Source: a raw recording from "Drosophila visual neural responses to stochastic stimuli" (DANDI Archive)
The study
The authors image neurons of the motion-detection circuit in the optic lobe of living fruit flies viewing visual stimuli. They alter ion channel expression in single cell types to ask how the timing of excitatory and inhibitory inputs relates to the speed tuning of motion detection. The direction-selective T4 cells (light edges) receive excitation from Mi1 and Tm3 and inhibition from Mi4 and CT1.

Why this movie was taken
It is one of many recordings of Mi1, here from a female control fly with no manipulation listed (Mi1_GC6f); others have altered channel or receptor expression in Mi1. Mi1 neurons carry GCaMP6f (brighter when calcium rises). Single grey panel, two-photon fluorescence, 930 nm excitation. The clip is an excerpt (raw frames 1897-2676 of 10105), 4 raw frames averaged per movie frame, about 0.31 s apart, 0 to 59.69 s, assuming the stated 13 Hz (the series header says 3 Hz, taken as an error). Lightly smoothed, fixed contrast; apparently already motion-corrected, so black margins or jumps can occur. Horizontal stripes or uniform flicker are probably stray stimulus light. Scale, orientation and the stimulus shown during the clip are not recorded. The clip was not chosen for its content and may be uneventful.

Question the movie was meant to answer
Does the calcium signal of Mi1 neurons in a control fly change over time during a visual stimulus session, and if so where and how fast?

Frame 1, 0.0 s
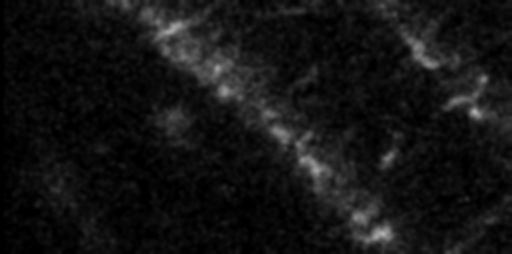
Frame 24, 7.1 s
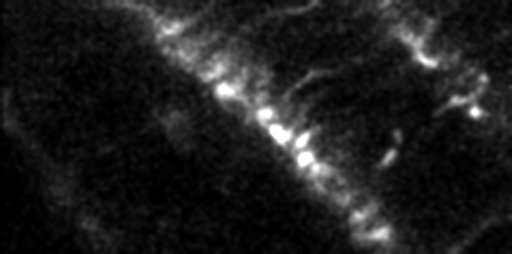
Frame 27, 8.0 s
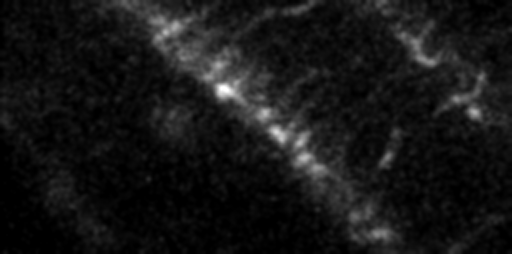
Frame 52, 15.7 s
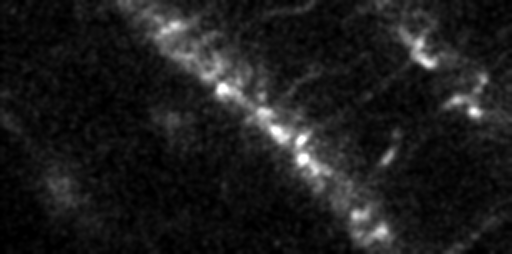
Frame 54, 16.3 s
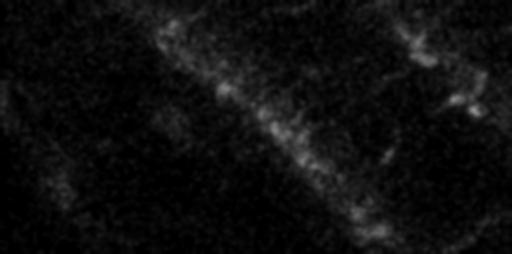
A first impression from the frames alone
The farther body changes form with the 10 s cycle: compact in the quiet half, an elongated diffuse streak in the rapid half. Seen in frames: the farther body is a compact blob at 1.5, 3.4, 4.9, 11.7, 13.5, 15.1, 32.3, 33.8, 42.5, 44.3 and 44.6 s, all in the quiet half of the cycle. In rapid-half frames (7.1, 8.0, 16.9, 18.2, 20.3, 28.9, 30.5, 48.3, 49.2 s) it gives way to, or is joined by, a longer faint streak. The streak begins to appear in step frames (15.7, 25.8, 45.8 s). The notes describe only brightness here. Established: stray display light is not focused by the scan and should not draw a local curved structure, so the streak is probably two-photon signal from tissue. Inference: either different labelled somata or neurites become active at onset, or the brain shifts in depth with the stimulus or with a behaviour it triggers. A cycle-locked depth shift would weaken the reading of the rapid half as pure calcium drive, and sideways registration would not reveal it. The structure is faint, so this needs measurement.

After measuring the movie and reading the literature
Fixed neighbouring bodies brighten at different times
In one fly, a faint cell body that seems to stretch in all six rapid halves of a ten-second cycle is best read as fixed neighbouring structures brightening at different times, although a small movement in depth could not be tested directly.

Two limits come first. Depth cannot be tested directly in a single-plane clip, and the source paper could not be opened. Everything below is one fly and six cycles.

Mi1 cells are columnar: each has a body outside the medulla and a fibre entering one column, so neighbouring bodies may belong to columns seeing different parts of the scene (established knowledge). The first reader saw a faint body turn from a compact blob into a streak with the 10 s cycle, and asked whether other labelled cells light up or the brain moves in depth.

The change of outline is there. The region is elongated in 6 of 6 rapid halves and compact in 4 of 6 quiet ones. The lower-right piece and the left-edge arc are brighter in the rapid half in 6 of 6 pairs; the compact body is dimmer in 4 of 6. Subtracting each body's surround keeps all three differences.

Nothing needs to deform. The pieces keep their peaks within about 2 px. Two fixed templates taken from the first 30 s describe the last 30 s somewhat better than one scaled template (R2 0.985 against 0.945 in rapid halves). The streak appears when the lower pieces are bright and the compact body is dim.

Are these cells driven by different parts of the display? For the compact body the evidence is good: it follows the top of the band rather than the middle in 11 of 12 halves. For the lower-right piece it is weaker: it follows the middle in 6 of 6 whole cycles but in only 5 of 12 halves, so its match is mostly the shared cycle. The band does show the matching contrast, dimmer at the top and up to 1.54 times brighter in the middle.

A depth shift keeps some weight. Two results speak for it: the two bodies correlate negatively (-0.34) once band activity is removed, and band activity leaves 22-37% of the phase differences unexplained. Against it, the fine structure of the parallel strand is as alike between halves (0.918) as within them (0.913, 0.919), while the body region is not. That test was checked only with a sideways shift, so a small or local movement in depth may contribute.

Seen: fixed pieces, different timing. Inferred: calcium as the cause, Mi1 identity and column membership. Five other movies give no fair repeat. The nearest opened paper plots C2 and C3 cell-body responses. What remains new is small: neighbouring bodies with different phase in one Mi1 recording. The practical point is to avoid treating this region as one cell.

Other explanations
1. Cycle-locked depth shift, alone or added to activity (about 0.15, raised from 0.07). For: A-B partial correlation -0.34 and the phase difference left after band regression; sideways registration would miss it. Against: fine structure of strand, near body and dots is as similar between halves as within (strand 0.913 and 0.919 within, 0.918 between; near body 0.876, 0.890, 0.884; dots 0.787, 0.763, 0.777), while the body region differs (0.692, 0.723, 0.657). A-B within rapid halves is +0.15, within quiet -0.21, and per half it is negative in 7 of 12, mixed. The control was a 1.5 px sideways shift, which moved the strand value only to 0.890 and did not lower the dot or near-body values as measured, so those two have little power. A small or local depth shift is not excluded.
2. One cell changing shape (under 0.02). Against: fixed peaks, A-B r=-0.16.
3. Stray display light (under 0.02). Against: two background patches unchanged, fixed local outlines.
4. Scattered or out-of-focus light (about 0.03 as the main cause; a likely contributor to the arc, whose surround rises 1.66-fold). Against for B: it survives surround subtraction.
5. Autofluorescent border for the arc only (about 0.05). Against: it changes with phase and follows the band middle in 6 of 6 blocks.

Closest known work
Nearest, PMC13211874 (opened by keyword passages): caption of Figure 3-figure supplement 1 gives calcium responses of C2 and C3 in medulla layers and in cell bodies to full-field flashes; Mi1 is also imaged with GCaMP6f. Same: visual calcium signals in optic-lobe cell bodies. Left as new: neighbouring bodies with different phase in one Mi1 recording, seen in one fly.
PMC10256145 (opened by keyword passages): Mi1 GCaMP6f in layer M10, suppressed by a dynamic surround. Same: Mi1 response depends on where the stimulus falls. Differs: bodies not imaged.
PMC7318612 (abstract only): axial motion artefacts in two-photon imaging, mouse; supports taking rival 1 seriously.
PMC6079023 (opened by keyword passages): Mi1 imaged in layers 8-10; passages read do not describe cell bodies.
PMC8371135 (opened by keyword passages): OFF-pathway receptive fields; background only.

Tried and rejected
Weakened my reading: B-middle pairing holds in 5 of 12 halves only; A-B partial correlation -0.34; band activity does not account for 22-37% of the phase difference. Earlier wording that both pairings survive removal of the cycle rested on r 0.57 (B-middle, but B-top was 0.42) and 0.54 (A-top, A-middle 0.26); for B that is not specific, and is withdrawn.
No use: sharpness overlaps between halves (quiet 0.155-0.182, rapid 0.155-0.174), and blurring raised the structure correlation. The 53% of variance explained by A, B and arc traces is partly circular, so held-out templates replaced it.
Lag: best at zero, too coarse at 0.31 s.
Raw-data handling: the clip is 4-frame averages, smoothed and registered. Averaging could blur or alias fast flicker, but it acts alike on all pixels and cannot place fixed local objects; smoothing cannot create 20 px lobes. Registration corrects sideways only, so it could hide a depth shift. Excerpting means six cycles out of a longer session; the full 10105 frames were not available.
Literature: eight completed searches, limited index.

